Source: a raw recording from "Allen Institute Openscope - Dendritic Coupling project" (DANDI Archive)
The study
Awake, head-fixed mice, free to run on a wheel, watch Gabor-patch sequences and natural movies. They were habituated to the patterns, which are violated in later sessions. Two depths of visual cortex are imaged at once with a dual-beam two-photon mesoscope, to test whether apical dendrite-soma coupling depends on how well input matches predictions.

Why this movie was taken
It is one recording of many, not chosen for what it shows, and may be uneventful. Male mouse 644972 (Rbp4-Cre;Camk2a-tTA;Ai93, 160 days), primary visual cortex, GCaMP6f in layer 5 pyramidal neurons (brighter when calcium rises with activity). Left: nominal 19 µm, aimed at apical dendrites. Right: nominal 286 µm, aimed at cell bodies. Contrast is fixed but set separately per panel, gamma 0.7; a bright cell can ghost at the same spot in the other panel. The clip covers 0 to 50.12 s in 160 frames, each averaging 3 raw frames at 9.5 Hz (about 0.3 s), motion-corrected and denoised by the authors, so fast events are blurred. Gabor sequences ('rotate' block: four 0.3 s images, 0.3 s blank, every 1.5 s) run throughout; surprise sequences at 7.9-12.1 and 28.9-33.1 s. Running is near zero (mean 1 cm/s at 2.5-5 s). Scale not recorded; view may be rotated or mirrored.

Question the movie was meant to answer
How does activity in the dendritic and somatic planes behave during regular and pattern-violating sequences, and is it related between planes?

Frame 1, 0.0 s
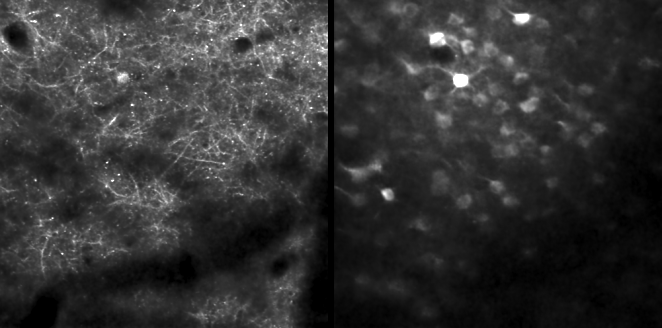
Layer 5 pyramidal neurons are filmed here at both ends. Their somata receive mostly feedforward and local input and fire the output spikes, while their apical tufts branch near the pial surface, where feedback and higher-order thalamic axons are known to arrive. Spikes travelling back up the trunk, or calcium spikes generated in the tuft, can link the two compartments, and GCaMP6f reports the resulting calcium. The experiment asks whether that link changes when a learned Gabor sequence is broken.

At this moment the superficial plane holds a dense mesh of thin dendrites and bright puncta, probably small dendritic segments in cross-section, interrupted by dark blood vessels. In the deeper plane most somata are dim, several with a darker centre, as expected when the indicator stays out of the nucleus, which suggests low resting calcium. A few are far brighter, and one shows its basal dendrites radiating from a uniformly filled soma. That cell could be firing, or could simply carry a lot of indicator; only change over time will separate these. The round blob among the dendrites sits at nearly the same spot as this soma, so it is probably its ghost in the other plane and should not count as dendritic coupling.

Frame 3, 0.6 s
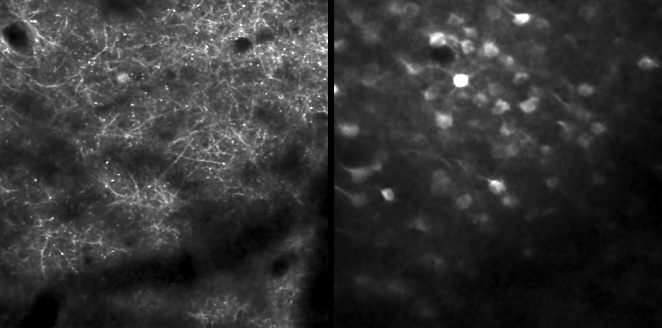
A group of layer 5 neurons has just fired, and others follow one step later. Within one 0.3 s step, calcium rises in at least six scattered somata, including one whose thin process brightens with it, which makes this broader than the firing of a single cell. One step later others join, among them a cell near the vessel, while most neighbours stay dim. Such sharp rises fit brief spike bursts reported by GCaMP6f. Turn-taking among a minority of cells is what differently tuned neurons would produce as the Gabor images change, but spontaneous firing remains possible without exact image times.

The brightest neuron's basal dendrites fade as the others rise, and the bright soma beside the vessel dims, so both were probably coming down from earlier activity. The first cell's soma is clipped at display maximum, but its suspected ghost among the dendrites dims too, supporting that reading.

In the superficial plane, several short dendritic segments brighten in the same 0.3 s step as the somata, and most fade by 0.6 s. One other segment, already bright at the start, loses its signal by then, a local calcium decay. The surrounding tuft mesh barely changes, so the somatic firing has small local dendritic counterparts in time, but no branch-wide one.

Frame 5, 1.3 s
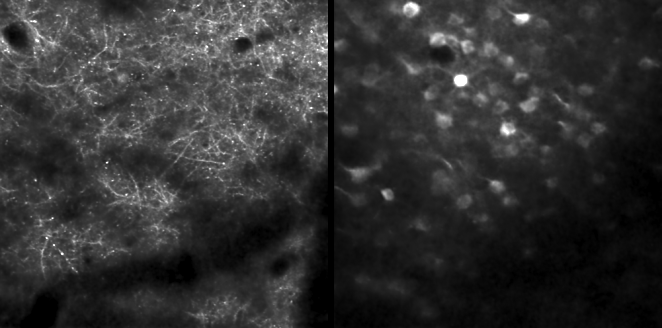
Activity passes from one set of layer 5 neurons to another, and this time several dendrites light up in the same step. The cells that fired by 0.6 s, including the one with the bright process and several scattered somata, lose calcium over the next 0.7 s, a decline compatible with GCaMP6f decay once spiking stops or slows. Meanwhile one soma jumps abruptly by 0.9 s and stays high, while another, far from it, climbs over both steps, suggesting continued or repeated spiking. Two thin processes in this plane also brighten, one after the other, without an obvious parent soma.

Among the tufts, branches meeting at a node beside the superficial vessel and several separate short segments brighten at 0.9 s, the step in which both somata start to rise, and most fade by 1.3 s. As they fade, a separate thin process lights up as a row of beads. This is probably calcium confined to a dendritic branch and its spines, though a beaded layer 5 axon could look similar. The 0.9 s dendrites fit back-propagating spikes from either soma, or shared input, and one coincidence cannot choose. The suspected ghost nearly vanishes, so the still-clipped bright soma has probably kept losing calcium.

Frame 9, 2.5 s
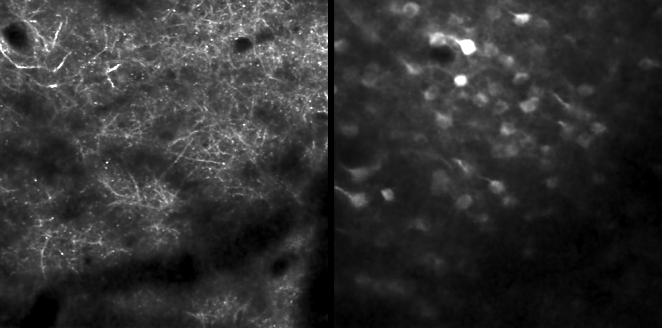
A new burst reaches both planes, and it brings the first strong, extended dendritic event of the clip. Calcium falls in the two somata that were high at 1.3 s, so their spiking has probably slowed or stopped. One thin process peaks alone at 1.6 s and fades. Then a soma beside the vessel brightens by 2.2 s, its nucleus still dark, and reaches display maximum at 2.5 s as an adjoining process lights up. This steep, growing rise fits a sustained spike burst.

Among the tufts, a short forked segment brightens at 2.2 s; by 2.5 s several long branches around the superficial vessel light up too, while the beaded process has faded. Near-simultaneous activation suggests one or a few tufts carrying back-propagating or dendritic calcium spikes. The branched shape argues against a ghost. The vessel-side soma is a candidate parent, but a second soma with a process also brightens by 2.5 s, so timing alone cannot assign it. No surprise sequence has begun.

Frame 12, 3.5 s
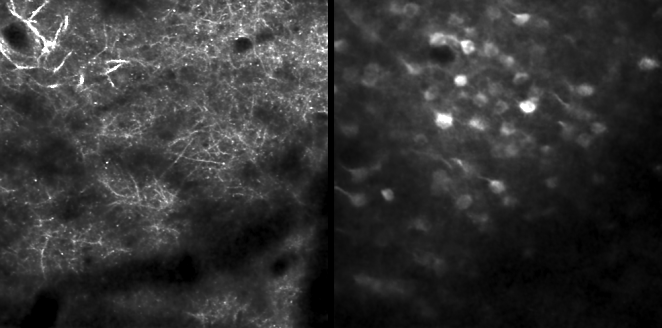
The tuft around the superficial vessel fires again, this time more strongly and widely. Its calcium partly falls by 2.8 s, returns by 3.2 s, and at 3.5 s floods thick branches that meet at a node beside the vessel, while the nearby forked segment brightens again. Two dendritic events are therefore more likely than one slow rise. The shared node suggests that many of these branches belong to one tuft, probably carrying a regenerative calcium spike or back-propagating spikes. Most of the surrounding mesh stays unchanged.

Among the somata, the vessel-side cell loses calcium by 2.8 s, its dark nucleus visible again, and does not rise with the second event. That weakens it as the parent, although a spike confined to the tuft could escape the soma. Two other somata climb from 3.2 s and several more join at 3.5 s. Their timing matches, but so many candidates, plus cells outside the field, leave the pairing open. This still precedes the first surprise sequence, so violation is not required.

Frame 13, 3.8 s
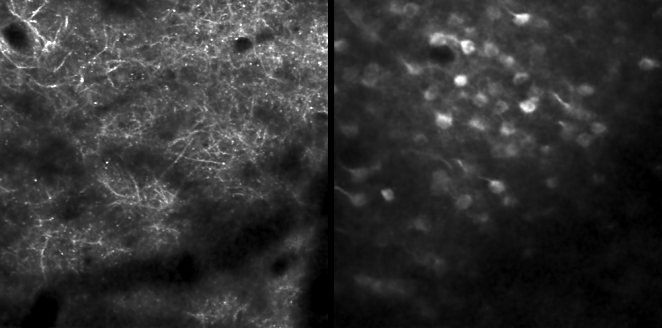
The dendritic event ends almost as abruptly as it began. Within one 0.3 s step calcium falls throughout the tuft around the superficial vessel, from the thick node to the outlying segments, and the forked segment fades with it. The surrounding mesh holds steady, so this is local calcium clearance rather than a focus shift. The speed fits GCaMP6f decay after a brief regenerative or back-propagating event, without a prolonged plateau. Because the forked segment has now risen and fallen with the tuft, it may belong to the same cell, though shared input to two neurons would look similar. The branches still glow faintly, so calcium has not fully cleared.

Among the somata, two bright cells and a few dimmer ones lose calcium in the same step. They remain possible parents, but joint decay cannot choose between them. Meanwhile a thin process in the deeper plane brightens without a matching tuft response, so activity in the two planes is not simply locked together.

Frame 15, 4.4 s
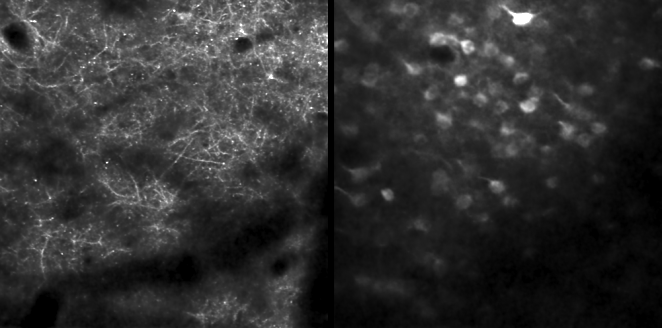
One layer 5 neuron now fires hard while the tuft around the superficial vessel returns to baseline. Its soma brightens at 4.1 s and again at 4.4 s until it clips, and calcium fills its proximal dendrites, so it is probably spiking repeatedly. The opposite course in the vessel tuft argues against this cell being that tuft's parent. A faint round patch at its matching spot among the dendrites is probably its ghost.

The tuft's remaining glow has almost gone by 4.1 s and does not return, so its calcium cleared within about 0.6 s of the peak. Two mid-field somata lose calcium alongside it and remain possible parents, but slow indicator decay would look alike in unrelated cells.

At 4.4 s a compact dendritic node with short arms lights up elsewhere in the superficial plane. No bright soma lies at the matching spot, so it is probably a real local dendritic event. It comes one step after the bright neuron starts to fire, so that cell is a possible parent. Another soma with a short process also rises, but nothing visible links it to the node.

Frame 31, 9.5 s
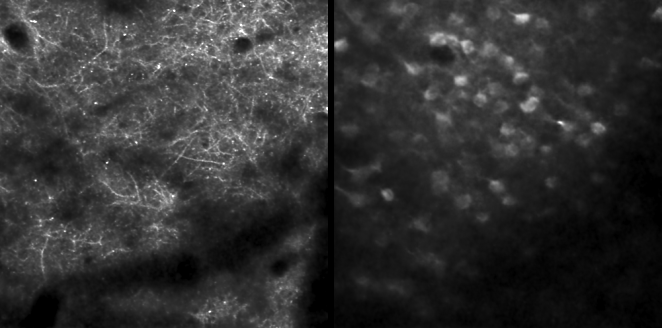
The first surprise sequences begin at 7.9 s, but activity up to 9.5 s stays sparse and individual, with no population surge in either plane. Before that, the soma clipped at 4.4 s holds its calcium for about a second and then declines slowly, while a few other somata, one with a short process, peak near 5 s. At 6.0 s two thick dendritic segments near a superficial vessel flare with no matching somatic jump, and are dark again by 6.9 s, just after a soma near the deeper vessel fires with its process. The order suggests local dendritic calcium or a parent outside the field.

At 8.5 s the compact node that lit at 4.4 s lights again, along with a branch beside the vessel, as a soma at the field's edge brightens. That soma was dim at 4.4 s. The cell that fired hard then is still raised and adds a small increase at 8.5 s, so it is the only one of the two that rises with the node both times, but its second rise is slight. In an earlier study with this kind of sequence only the fourth image was replaced (PMC10860604); if that holds here, the first unexpected image comes at about 8.8 s, after this rise began. Because the node also fired during regular sequences, violation is not required. By 9.5 s the node has largely faded, and a different deep process and neighbouring soma have brightened.

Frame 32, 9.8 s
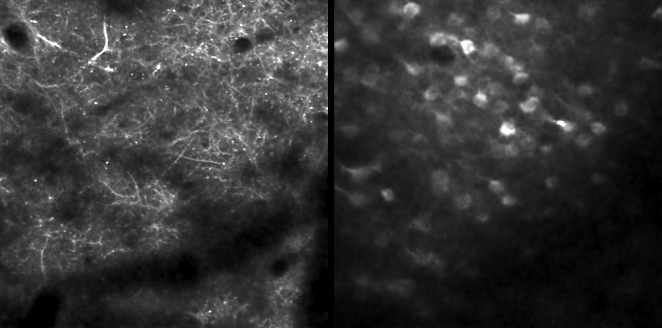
The broadest recruitment of layer 5 neurons in a single 0.3 s step so far now comes together with two dendritic segments in the superficial plane, the closest match between planes since 3.5 s. Calcium jumps in at least seven cells, including a soma beside the deeper vessel, a mid-field soma, a third between them and one near the field's edge, though most neighbours hold steady. The process that was already bright at 9.5 s brightens further along its length, and its adjoining soma rises too. A thin dendrite's high surface-to-volume ratio could make its calcium signal larger, although the process may belong to another cell.

Among the tufts, a long curved dendrite, faint a moment ago, and a segment by a vessel light up sharply, with a short piece nearby. Their elongated shapes and lack of bright somata at matching spots argue against ghosts. Back-propagating spikes or dendritic calcium spikes fit, but several simultaneous somata leave the parent unknown. The mid-field soma also burst at 0.9 s, when the curved dendrite brightened faintly, so it is a modest favourite. This falls within the surprise period, yet large coincidences preceded it at 0.3 and 3.5 s, so it does not by itself show a violation response.

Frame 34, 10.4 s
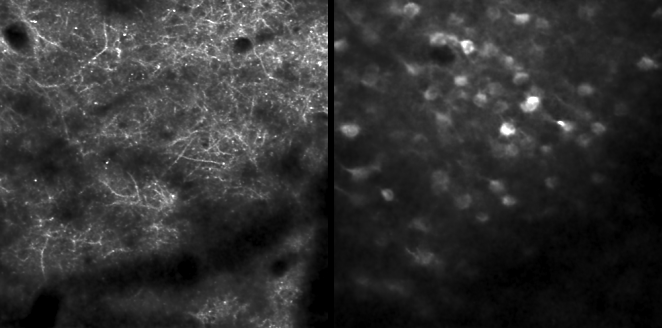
The coincidence between planes lasts one more step and then breaks up together, which narrows the list of possible partners. By 10.1 s the soma beside the deeper vessel and the mid-field soma with radiating dendrites gain more calcium, while the curved dendrite and the vessel-side segment stay high. All four drop by 10.4 s. The soma between those two cells is already fading at 10.1 s, so it fits the dendrites less well. Of the two remaining, the vessel-side soma also burst at 2.5 s without this dendrite, whereas the mid-field soma's 0.9 s burst came with its faint brightening, so the mid-field soma is the better candidate. Shared timing fits back-propagating spikes or tuft calcium spikes, but common input to unrelated cells remains possible.

Activity then passes to other neurons. At 10.4 s a soma near the mid-field cell jumps abruptly, as do two somata near opposite edges of the field, and a thin, beaded dendrite near the curved one brightens. The burst that began at 9.8 s has thus recruited more than a dozen cells in turn. It falls within the surprise period, but the bursts at 0.3 and 3.5 s reached a similar scale during regular sequences.

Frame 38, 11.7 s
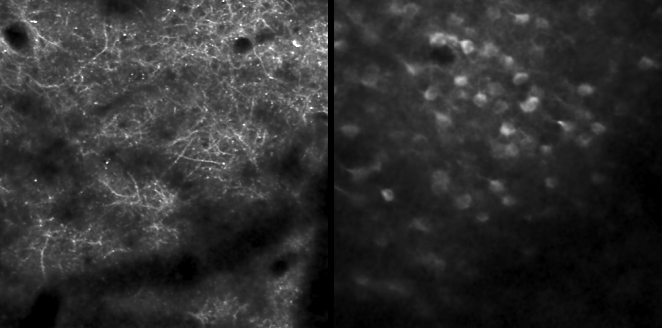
Most of the recently active layer 5 neurons are now quieting, even though the surprise sequences continue. The soma that jumped at 10.4 s and the mid-field cell near it hold high calcium through 10.7 s, then fall quickly by 11.0 s and more slowly to 11.7 s. Bright somata toward the field's edges fade too, and the process leading into one soma shrinks to a small bright tip. These tails fit GCaMP6f decay after spiking slows, perhaps with a few late spikes. Two other somata peak slightly later, around 10.7 to 11.0 s, so the cells do not switch off together.

Among the tufts, a short row of puncta goes dark by 11.0 s as a compact spot beyond the superficial vessel lights up, peaks near 11.3 s and begins fading. No bright soma occupies its matching site, arguing against a ghost. It is probably calcium in a thick dendritic segment seen partly end-on. Because it rises while most somata decline, this event has no clear somatic partner in view.

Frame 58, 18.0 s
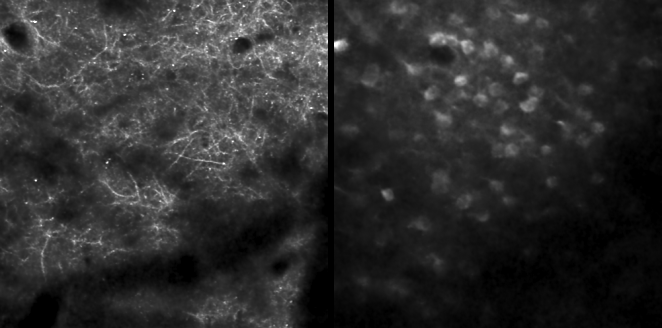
Layer 5 activity thins out once the surprise sequences end at 12.1 s, but a clear dendritic event follows within about a second. The compact dendritic spot has faded by 12.6 s, while an edge soma with spreading processes and another soma across the field brighten briefly. At 13.2 s calcium fills a long branch leaving the superficial vessel and several segments beyond it, including the compact node already active at 4.4 and 8.5 s. No soma jumps in that step. By 13.9 s the branch is nearly dark, and only then do two somata become high, one with a short process. The dendrites therefore lead these cells, which makes them poor parents. One of the somata still holds calcium at 14.8 s.

By 15.8 s both planes are quiet. At 17.0 s a thick tuft branch and smaller segments nearby flare, peak at 17.3 s and are dark by 18.0 s. An edge soma starts rising only at 17.3 s, reaches display maximum at 17.7 s and is already falling at 18.0 s. It could be a delayed partner, but the tuft clearly starts first. A local dendritic calcium spike or a parent outside the field also fits. In mouse V1 almost every tuft transient was also seen in the cell's own soma (PMC6974354), which favours the unseen parent. Such events during regular sequences again show that neither plane needs a violation to become active.

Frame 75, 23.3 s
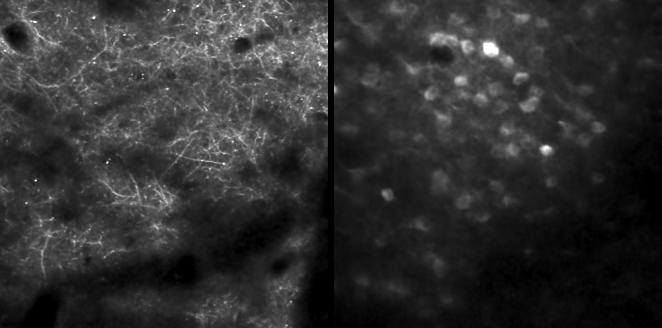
Layer 5 goes through its quietest stretch so far, then two neurons fire hard while the tufts respond only at small spots. The edge soma that reached display maximum at 17.7 s has lost most of its calcium by 18.9 s, which fits a short burst rather than sustained spiking. Few cells change until one mid-field soma brightens at 21.4 s, its nucleus still dark, and returns near baseline by 22.4 s. By 23.3 s a soma near the deeper vessel jumps to display maximum, and a small soma farther away, only slightly raised at 22.4 s, brightens strongly.

No tuft lights up branch-wide with these rises, but one short dendritic segment brightens at 23.3 s and a punctum elsewhere does so faintly. This is nearly the reverse of 17.0 s, when a tuft flared before any soma. Back-propagating spikes weaken toward distal tufts, and in mouse V1 about 40% of somatic transients went undetected in the tuft (PMC6974354), so they may have failed here, but these cells' tufts may also lie outside the imaged plane. Regular sequences continue throughout, so the stimulus does not reliably drive individual neurons to burst, even though the averaged signal in both planes rises and falls weakly with each 1.5 s sequence.

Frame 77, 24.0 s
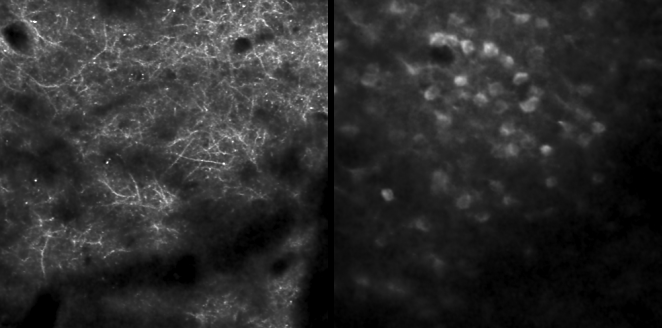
Both neurons that fired at 23.3 s are now clearing calcium, and no new group takes over. The soma near the deeper vessel drops out of clipping by 23.6 s and falls again by 24.0 s, when uneven texture inside the cell reappears. The smaller soma fades over the same two steps but stays brighter than most neighbours. Neither rebounds, so each probably fired a short burst and then slowed or stopped, leaving GCaMP6f decay to set the time course. Their parallel decline does not show that they are connected.

The short dendritic segment that brightened with them holds through 23.6 s and fades by 24.0 s, on much the same course, so it may belong to one of these cells or share their input. The rest of the tuft mesh stays essentially unchanged, so no delayed branch-wide event follows these bursts within 0.7 s. That still cannot separate failed back-propagation from tufts lying outside the imaged patch. Gabor images fall within this interval too, yet they recruit no clear new burst, in keeping with sparse, unreliable firing of single cells during regular sequences.

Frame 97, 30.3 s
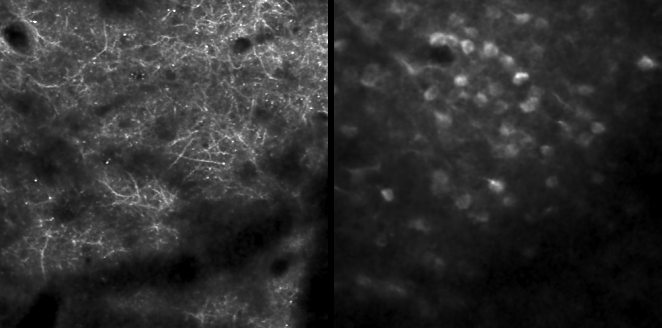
Layer 5 firing stays sparse until about the start of the second surprise period at 28.9 s, then several neurons fire in turn. Before it, two widely separated somata brighten at 25.8 s and are back near baseline by 27.1 s, with short bright dendritic segments among the tufts at 25.8 to 26.5 s. The soma near the deeper vessel that burst at 23.3 s fires again at 27.4 to 27.7 s and is declining at 28.1 s, when both planes are nearly quiet. A mid-field soma then rises at 28.4 to 28.7 s, still in regular sequences.

At 29.0 s a feathery patch and an adjoining process across the vessel, probably branching dendrites, fill with calcium, and the vessel-side soma bursts once more, reaching display maximum at 29.3 s. Both have largely faded by 30.3 s, when three other somata are high, one with a short process. The vessel-side soma's burst just before the surprise period shows that it does not need a violation to fire.

The tuft mesh shows no branch-wide response at either moment. In an earlier study with this kind of sequence only the fourth image was replaced (PMC10860604); if so here, the 29.0 s rise precedes the first unexpected image by almost a second, whereas the 30.3 s firing follows it. Ordinary turnover could explain both, and one coincidence cannot decide. Failed back-propagation or tufts outside the imaged plane would explain the mismatch.

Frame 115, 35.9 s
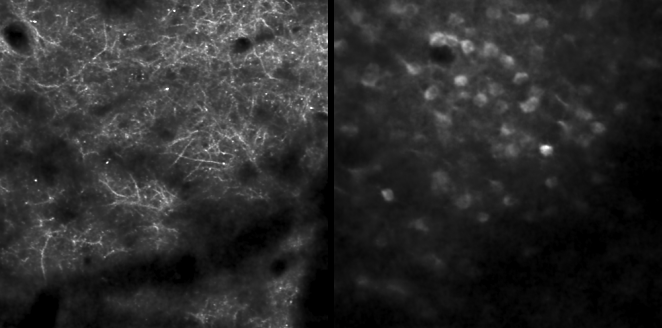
Layer 5 firing stays sparse through the rest of the surprise period, but short dendritic branches now join it, and the strongest burst of this stretch comes after regular sequences have resumed. While the three somata that were high at 30.3 s hold their calcium, two separate dendritic pieces light up at 30.6 s, one of them forked, and a cluster of puncta follows at 30.9 s. All are nearly dark by 31.5 s. The match in time is close, but the somata began one step earlier and none can be traced to the branches. A soma with a process near the deeper vessel then flares at 31.8 s, and at 32.5 to 32.8 s a thin dendrite and an edge soma across the field from each other brighten together, so they probably belong to different cells.

After the surprise period, one soma rises modestly at 34.0 s, dips, and jumps at 35.3 s to display maximum at 35.6 s, probably a few spikes followed by a stronger burst. A compact punctum and a patch of branching dendrites nearby brighten with that jump and fade with it by 35.9 to 36.2 s. They lie away from the soma's matching spot, so they are unlikely to be its ghost. The punctum had also risen faintly with this soma's burst at 23.3 s, which makes it a plausible piece of the same neuron, although two coincidences do not prove coupling.

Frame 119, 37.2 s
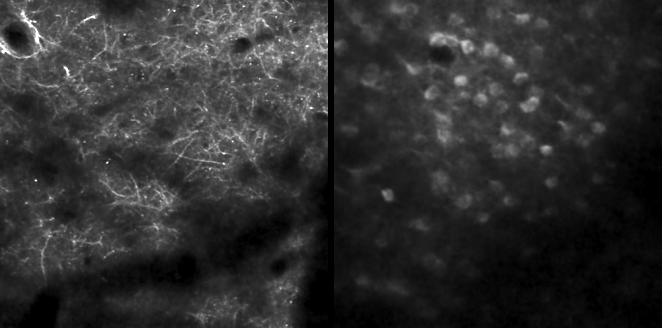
A strong, spatially extended dendritic event now begins during regular sequences, with only a modest somatic rise in view. Branches skirting a superficial vessel, quiet at 36.6 s, fill with calcium at 36.9 s and nearly encircle it by 37.2 s. A short thick segment and another dendrite some distance away brighten on the same two steps, while the surrounding mesh stays steady. This shared onset suggests one tuft cut into pieces by the imaging plane, carrying a dendritic calcium spike or back-propagating spikes; common input to several tufts is an alternative. The arc around the vessel runs beside the one that lit at 2.5 and 3.5 s rather than along it, and the forked segment of that event stays dark, so this is probably a different tuft sharing the same territory.

One mid-field soma starts to brighten at 36.9 s and rises further by 37.2 s. It is a candidate parent, but its response is small, and a tuft-confined spike or a parent outside the field fits too. No bright soma lies at the matching sites, which argues against ghosts.

The soma that burst at 35.6 s has meanwhile lost much of its calcium, as have the punctum and branching dendrites that rose with it, strengthening their match only slightly.

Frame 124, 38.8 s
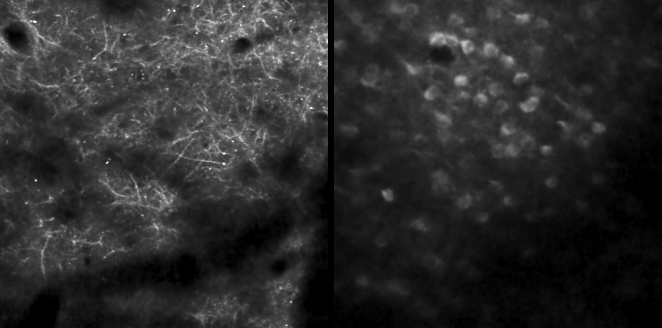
The dendritic event ends as a single transient, and neither plane follows it with a new burst. Calcium drops steeply by 37.5 s in the branches encircling the superficial vessel, in the short thick segment and in the more distant dendrite. Only a weak trace remains at 37.8 s, and all three are near baseline by 38.1 s. Having risen and fallen together, they more probably belong to one tuft, though shared input to several tufts would look similar. Unlike the tuft that fired again at 3.5 s, this one does not reactivate, and the short decay argues against a prolonged plateau.

Among the somata, a mid-field cell, probably the candidate parent, loses calcium over the same steps and stays low after 38.1 s. That keeps it plausible, but another soma also fades gradually, and indicator decay cannot identify a partner. The remaining cells change little while regular sequences continue, again showing that the stimulus does not reliably drive them.

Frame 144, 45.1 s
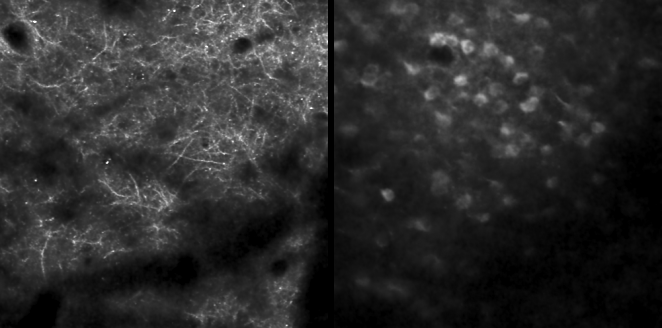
Layer 5 activity stays low and scattered through most of this stretch of regular sequences, with one neuron standing out. Beside the deeper vessel, a soma brightens by 39.7 s and reaches display maximum at 40.0 s. Its calcium falls by 40.7 s and rises again at 41.0 to 41.3 s, so the cell most likely fired twice, and it then declines to 42.9 s. A neighbouring vessel-side soma follows the same double rhythm, at 39.7 and 41.3 s, which suggests shared drive. A mid-field soma also bursts at 40.0 s and has dimmed by 41.0 s, and another brightens briefly at 41.3 s.

At 42.9 to 43.2 s a thin process flares while a soma in the mid-field cluster brightens modestly; both then fade. They lie apart with no visible connection, so probably belong to different cells. A soma with a process on the vessel's other side rises slightly at 44.1 s.

The tuft mesh shows no strong branch-wide response at these moments. At 39.7 to 40.0 s, however, the long curved dendrite from 9.8 s brightens faintly. Its only three rises, at 0.9, 9.8 and 40.0 s, coincide with the three bursts of that mid-field soma, which makes this the best soma-tuft pairing so far, though the weak signal and the small number of events leave chance or shared input possible. The vessel-side cell's repeated firing has no visible tuft partner; its tuft may lie outside the imaged patch.

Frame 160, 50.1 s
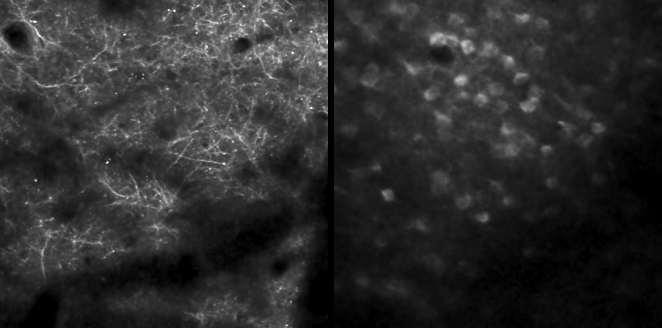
Layer 5 is quiet until about 48 s, then produces one of the clip's cleanest coincidences between planes, during regular sequences. Both planes are near baseline at 47.6 s. From 48.2 s, peaking at 48.5 s, calcium fills the branch skirting a superficial vessel, a long curved dendrite and a short thick segment nearby, while a single soma deep in the field jumps on the same two steps, its neighbours barely changing. Only the vessel-skirting branch overlaps the dendrites active at 37 s. The arc around the vessel and the separate pieces of that event stay dark, so this is probably another tuft with overlapping territory, or part of that tuft, carrying a dendritic calcium spike or back-propagating spikes. Branch-specific events were rare in V1 layer 5 tufts (PMC6974354), which favours different neurons.

The dendrites lose most of their calcium by 49.2 s and keep only a trace at 50.1 s, whereas the soma fades more gradually, as its larger volume could explain. It is the best candidate parent here, but it lies half a field or more from these branches, far for a roughly vertical apical trunk, so shared input or an unseen parent remains possible. Across the clip, both planes act sparsely, their bursts tend to fall together without consistent pairing of cell and tuft, and no clear violation effect emerges.

